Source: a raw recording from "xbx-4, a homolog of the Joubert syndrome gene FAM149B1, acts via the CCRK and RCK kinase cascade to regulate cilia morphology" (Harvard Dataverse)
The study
The authors study XBX-4, the worm homolog of the Joubert syndrome protein FAM149B1, in sensory cilia. The collection holds GFP time-lapses of AWA, amphid and phasmid cilia in wild type and dyf-18 mutants (DYF-18 is the worm CCRK kinase), made for kymographs and particle velocities. It includes recordings used for kymographs and ones filed as not moving or discarded; the category of this one is not given.

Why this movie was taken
It is one of the wild-type AWA recordings. A live worm head is imaged at the cilia of the AWA olfactory neuron. Grey is XBX-4::GFP from a gpa-4-derived AWA promoter (promoter and tag order inferred from the file name); dendrites and autofluorescence may also appear. Single panel, single plane, one channel (488 nm), 512 x 512 px, 0.133 µm per pixel; 269 frames, 0.301 s apart, 0 to 80.6 s. No stimulus is recorded; age, immobilisation and orientation are unknown. Frames are lightly smoothed, with fixed contrast (gamma 0.5; brightest spots may clip) and no bleach correction. The stack was probably motion-aligned, so shifting black edges and whole-image jumps or rotations can be artefacts.

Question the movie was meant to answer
Where is XBX-4::GFP in wild-type AWA cilia, and does any of the signal move along them; if so, in which direction and how fast?

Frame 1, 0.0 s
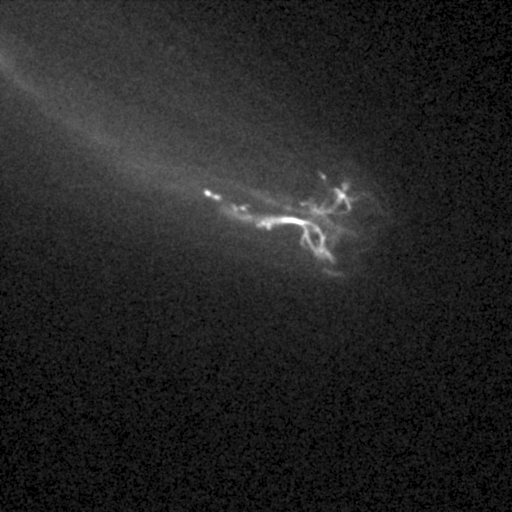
The two AWA olfactory neurons each send a dendrite to the nose, where it ends in a cilium that splits into a tree of fine branches lying against the amphid sheath glia. In earlier work, this membrane carried receptors such as ODR-10, which detects diacetyl. Cilia make no protein of their own, so intraflagellar transport (IFT) supplies them: kinesin-2 motors carry trains along axonemal microtubules toward the tips, and dynein-2 brings them back. The experiment asks whether XBX-4, the worm homolog of a Joubert syndrome protein, rides this system or simply resides in the cilium.

At the start, XBX-4::GFP already fills the cilium. It is most concentrated in a curved stretch a few micrometres long, probably the proximal trunk, and continues into thinner branches that fork, and at least in projection cross, toward the nose tip. The fainter second tree is probably the partner AWA's cilium, partly out of focus. Behind the trunk, the signal becomes patchy and ends in two compact spots; these could be protein pooled near the ciliary base or in the distal dendrite, backward-running branches, or autofluorescence. The trunk's brightness may reflect bundled microtubules or greater thickness as much as enrichment. One frame cannot show transport. Earlier work measured IFT in AWA only along the proximal stalk (PMC11593760), so the trunk is the natural track to watch, but its core is clipped here and could hide moving particles.

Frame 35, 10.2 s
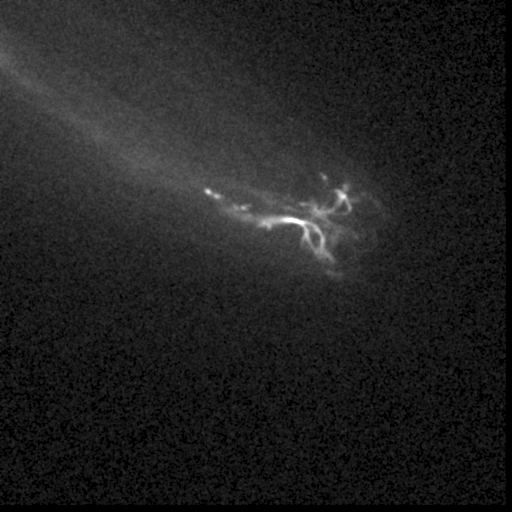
XBX-4::GFP keeps the same layout for ten seconds. The trunk remains the brightest part, the forked branches of both trees keep their shape, and no discrete particle can be followed toward the tips or back. In other worm cilia, IFT trains run at roughly 0.5 to 1.3 µm/s, so ten seconds would carry a train several micrometres, along much of one branch. The stable layout suits either a mostly resident, anchored pool or continuous traffic. It does not exclude transport, because the trunk core, where traffic should be densest, is still clipped and cannot show small moving peaks.

The spots behind the trunk also hold their places relative to it, which argues against vesicles in active dendritic transport and leaves an anchored pool, branch ends or autofluorescence. The label does fade: the rear of the trunk, the rear spots and the segment beyond the nearer branches each lose about a fifth to a third of their signal, while the branch loop loses little. The faint arcs near the nose stay clear. Bleaching together with a small tilt or focus shift explains this uneven loss better than protein redistribution.

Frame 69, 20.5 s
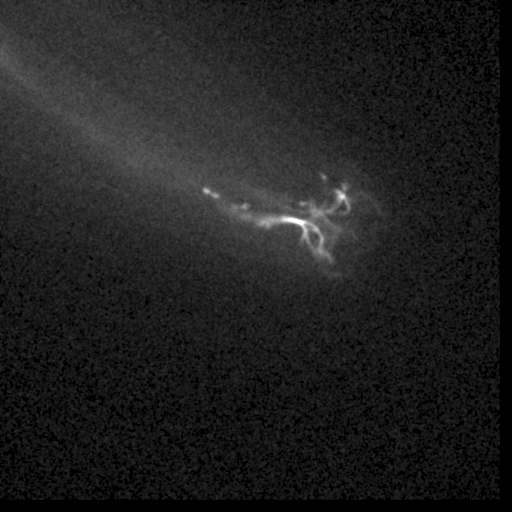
The AWA cilia hold the layout of their XBX-4::GFP for another ten seconds: the trunk stays brightest and the nearer branches keep their loop. The signal within the loop is no longer quite the same, because its outer limb and tip lose roughly a quarter to two-fifths of their starting brightness while the inner limb keeps almost all of its own. A real shift of protein between limbs is possible, but the limbs probably lie at different depths and a slight tilt would do the same. No discrete bright particle advances or returns through the branches, although at usual worm speeds an IFT train would need roughly 5 to 14 seconds to cover their approximately 7 µm. Faint or closely spaced trains could still be hidden in the continuous signal, above all in the clipped trunk. Stability need not mean anchoring either, because freely diffusing protein would also keep a constant profile while its molecules exchange.

The spots behind the trunk stay put while falling to about half their starting signal, further weakening the idea of travelling vesicles. The faint arc nearest the nose is clearest around 18.6 s and then weakens a little, which fits small focus changes better than protein moving in and out.

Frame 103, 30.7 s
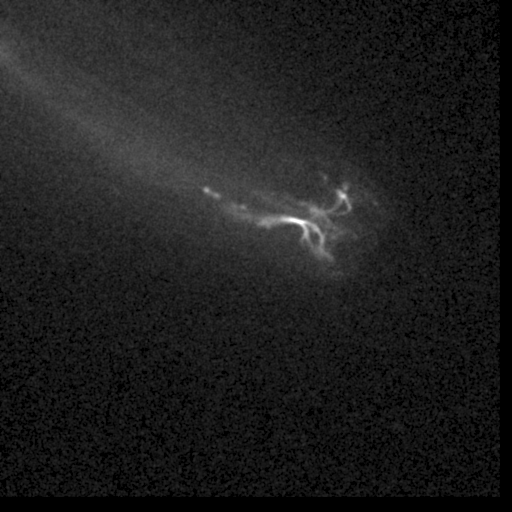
The AWA cilia give a first hint that XBX-4::GFP moves. As bleaching brings the edges of the bright trunk out of saturation, a slightly brighter patch advances from its rear shoulder toward the fork between about 24 and 26 s, covering roughly 1 µm at about 0.7 µm/s. That is close to the 0.75 to 0.79 µm/s of anterograde IFT in the middle segments of other worm cilia (PMC3112216), but one faint track over a short distance is tentative. The change is only a few percent above a continuous pool, which explains why the trunk looks steady by eye. The branch loop shows no comparable track in either direction, so most of the protein there still looks stable or rapidly exchanging.

The spots behind the trunk and those beside the second tree keep dimming without travelling, and the strand leading back from that tree loses contrast with them. Their joint decline fits bleaching with some focus drift better than protein leaving. The strand may be the partner cilium's own trunk, though a branch running backward could look similar.

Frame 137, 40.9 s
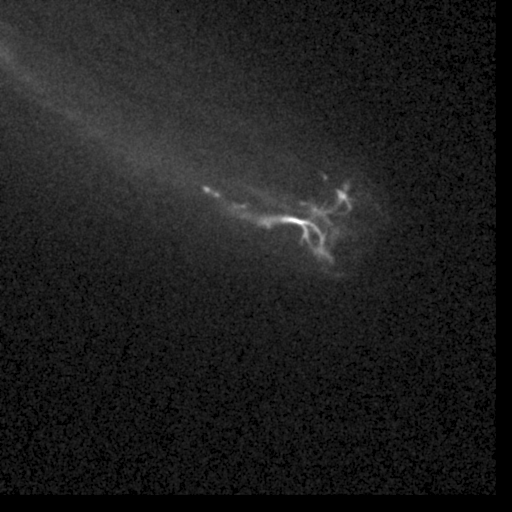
XBX-4::GFP now moves visibly along the AWA trunk toward the branches. Between about 30.5 and 38 s three successive brighter patches start in the rear part of the bright stretch and advance toward the fork, each at about 0.7 µm/s over 1.5 to 2 µm. The distance grows steadily with time in one direction, which a sideways shift of the head, brightening every point at once, would not produce. The speed matches anterograde IFT in the middle segment of other worm cilia, so XBX-4 is probably riding kinesin-2-driven trains, although no motor is labelled here. The moving fraction is small against a larger pool that keeps its layout, and no equally consistent movement runs back.

The fading is interrupted at about 38.2 to 38.5 s, when the trunk, its rear end, the far pair and the segment beyond the branches brighten together within two or three frames by roughly a tenth to a fifth. The second tree and the outer branch do not. So abrupt and simultaneous a gain points to a focus change, not protein arriving. The nearer streak recovers only slightly and remains near a third of its starting signal, so bleaching still explains most of the earlier loss. Its elongated shape suggests a fine process or a stretch of distal dendrite, though autofluorescence remains possible.

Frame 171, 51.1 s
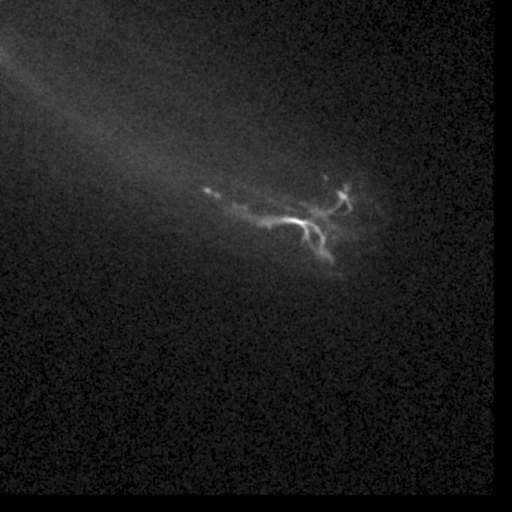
The AWA trunk keeps sending XBX-4::GFP toward the branches. A clear moving patch leaves the rear of the bright stretch near 48 s and reaches the neighbourhood of the fork about two seconds later, at close to 0.7 µm/s, with a dimmer gap following it at a similar slope. Patches and gaps travelling in the same direction suggest a train of uneven load passing through a standing pool. The pool itself, in the trunk and the branch loop, keeps its layout, and no consistent track returns. Beyond the fork the patch cannot be followed securely, perhaps because its cargo divides among branches or leaves the focal plane.

The streak behind the trunk dims again in place, while the strand leading back from the second tree and the segment beyond the nearer branches show no lasting loss. The trunk also weakens, probably through bleaching, which makes its moving patches easier to resolve. The farther spots persist as a close pair, consistent with a fixed pool in the dendrite or ciliary base, or with autofluorescence, not a travelling vesicle.

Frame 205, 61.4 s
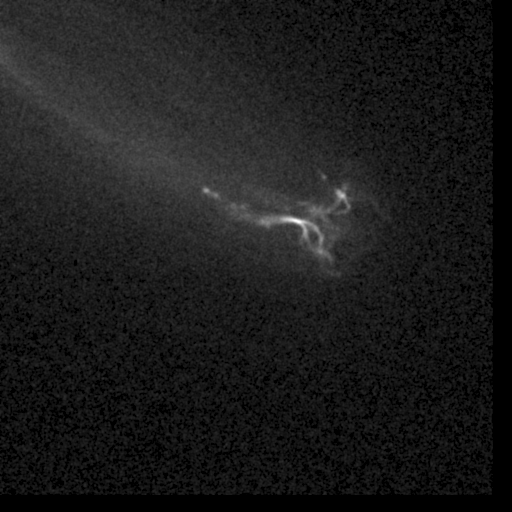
XBX-4::GFP movement toward the branches is at its clearest in this interval. A bright patch enters the visible part of the AWA trunk near 54.4 s and advances about 2 µm to the fork region by 57 s, at roughly 0.75 µm/s, and at least one weaker patch or gap follows at a similar slope. Forward-moving signal clearly outweighs backward-moving signal in the trunk. This is the behaviour expected of cargo carried on anterograde IFT trains; diffusion would spread a patch in both directions instead of carrying it one way. Retrograde return is not seen. Particles of similar strength might be missed in part, so weak or evenly spread return traffic remains possible.

The standing pool keeps its form: the trunk stays brightest and the branch loop holds its shape as everything slowly bleaches. The segment beyond the nearer branches and the arc nearest the nose briefly stand out more from their surroundings, suggesting fine branches near the edge of the focal plane, while the strand leading back from the second tree weakens. These changes happen in place and need no protein movement.

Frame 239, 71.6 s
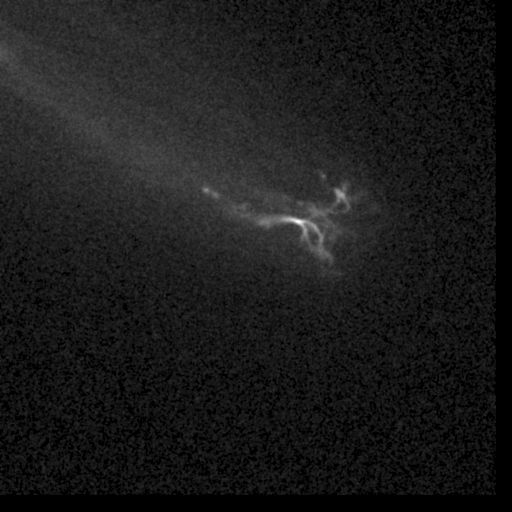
The AWA trunk is still delivering XBX-4::GFP toward the branches after seventy seconds. A patch starts from the rear of the bright stretch near 69.9 s and advances toward the fork at about 0.7 µm/s, followed by a dimmer gap on the same slope. The speed has not changed noticeably since the first clear tracks, so bleaching and the long illumination have not stalled transport. The larger standing pool keeps its layout, but that says nothing about how fast its molecules are replaced; photobleaching one branch and watching it refill would separate anchored protein from diffusing or delivered protein.

Between the two trees, a faint curved strand becomes easier to see by 69.8 s. It shows along its length, not extending from one end, so it is probably an existing fine branch coming nearer the focal plane, not new growth or a wave of protein entering. The arc nearest the nose and the segment beyond the nearer branches fade meanwhile, which fits a small depth change. The farther close pair behind the trunk stays fixed, again unlike travelling vesicles.

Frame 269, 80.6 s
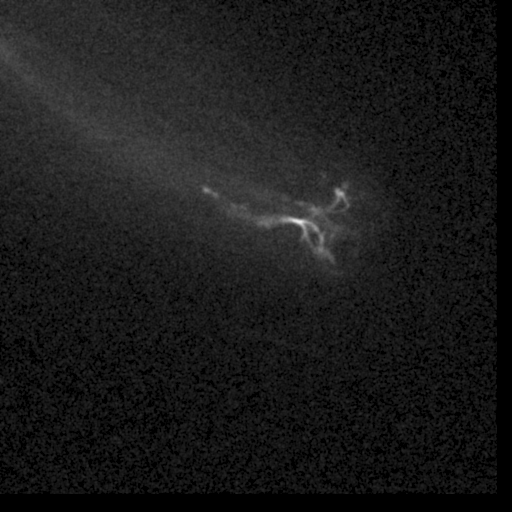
The AWA cilia finish the recording with XBX-4::GFP in the layout it began with, brightest in the trunk and continuous through the branch loop, but much dimmer. One more patch advances toward the fork from about 72.8 to 75 s at roughly 0.7 µm/s. After about 75 s the fluctuations no longer favour one direction; the signal is now weak, so this may reflect lost contrast as easily as a pause in transport. Wild-type AWA therefore holds XBX-4 as a large standing pool with a smaller fraction moving from the base side toward the branches, most simply as anterograde IFT cargo.

The small spot beside the second tree fades in place, and the strand leading back from that tree sinks to the level of its surroundings, while the segment beyond the nearer branches stays faintly visible. Bleaching with small depth changes explains this best. The farther pair behind the trunk remains fixed and faint, patchy signal links it toward the trunk. That alignment favours protein in the distal dendrite, a side process or near the ciliary base over unrelated autofluorescence, though a marker for the base would be needed to decide.

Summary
The AWA olfactory neuron ends at the nose in a cilium that divides into fine branches, a large membrane surface for odour receptors. The cilium makes no protein, so proteins enter from the dendrite and spread by diffusion or by intraflagellar transport (IFT), in which motors carry trains along microtubules.

XBX-4::GFP already occupied the trunk and branches at 0.0 s and kept that layout to 80.6 s. The branches neither grew nor retracted visibly. Within this standing pool, faint brighter patches moved along the trunk toward the fork. They appear tentatively at 24 to 26 s, clearly from about 30.5 s, and recur near 32, 35, 48, 54, 70 and 73 s. The second tree, probably the partner AWA's cilium, also kept its main form.

The signal fell throughout, to less than half in the trunk and outer branch and to about a quarter or less in the pair behind the trunk, probably mostly by bleaching. A sudden partial brightening at 38.2 to 38.5 s, affecting the trunk and rear pair but not the second tree, was probably a focus change. Finer structures changed in visibility without travelling.

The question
Location is clear: XBX-4::GFP lies along the AWA trunk and into its branches, strongest in the trunk, with patchy signal behind it. Whether that rear signal is dendrite, side process, ciliary base or autofluorescence is unresolved.

Some of the signal moves, and the direction seen is anterograde, from the rear of the trunk toward the branches. Eight tracks over about 1 to 2 µm gave 0.66 to 0.76 µm/s, close to the 0.75 to 0.79 µm/s of anterograde IFT in the middle segments of other worm cilia (PMC3112216). XBX-4 is therefore probably an IFT cargo here, although no motor or train protein is labelled. The patches stood only a few percent above the pool. Before about 24 s the clipped trunk could hide them, and after 75 s the signal no longer favoured a direction. No consistent retrograde track was found, and none in the branches in either direction; bright particles should have been detected there, but faint or crowded ones could be missed.

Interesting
1. Movement is resolved toward the branches but not back. Returning XBX-4 may ride smaller or faster trains, return by diffusion, or be lost in the bright pool. Confidence in the forward tracks is good for this one trunk; confidence that return is absent is low. Bleaching the trunk first and imaging faster, with an IFT marker such as OSM-6 in a second colour, would test it.

2. The compact pair stays fixed about 7 to 10 µm behind the bright trunk, with patchy signal between them. Two other wild-type recordings also show stationary spots on side processes near the AWA ciliary base, so a side process or a pool near the base is plausible. I am confident that it is stationary, but not of its identity. A transition-zone marker such as MKS-5, and a worm lacking the transgene to check autofluorescence, would settle it.

3. Two nearer branches appear to rejoin, forming a loop that persists throughout. They may touch, be held together by the sheath glia, or only overlap in projection. Overlap is the safest assumption. Z-stacks of a membrane marker or electron tomography would distinguish these.

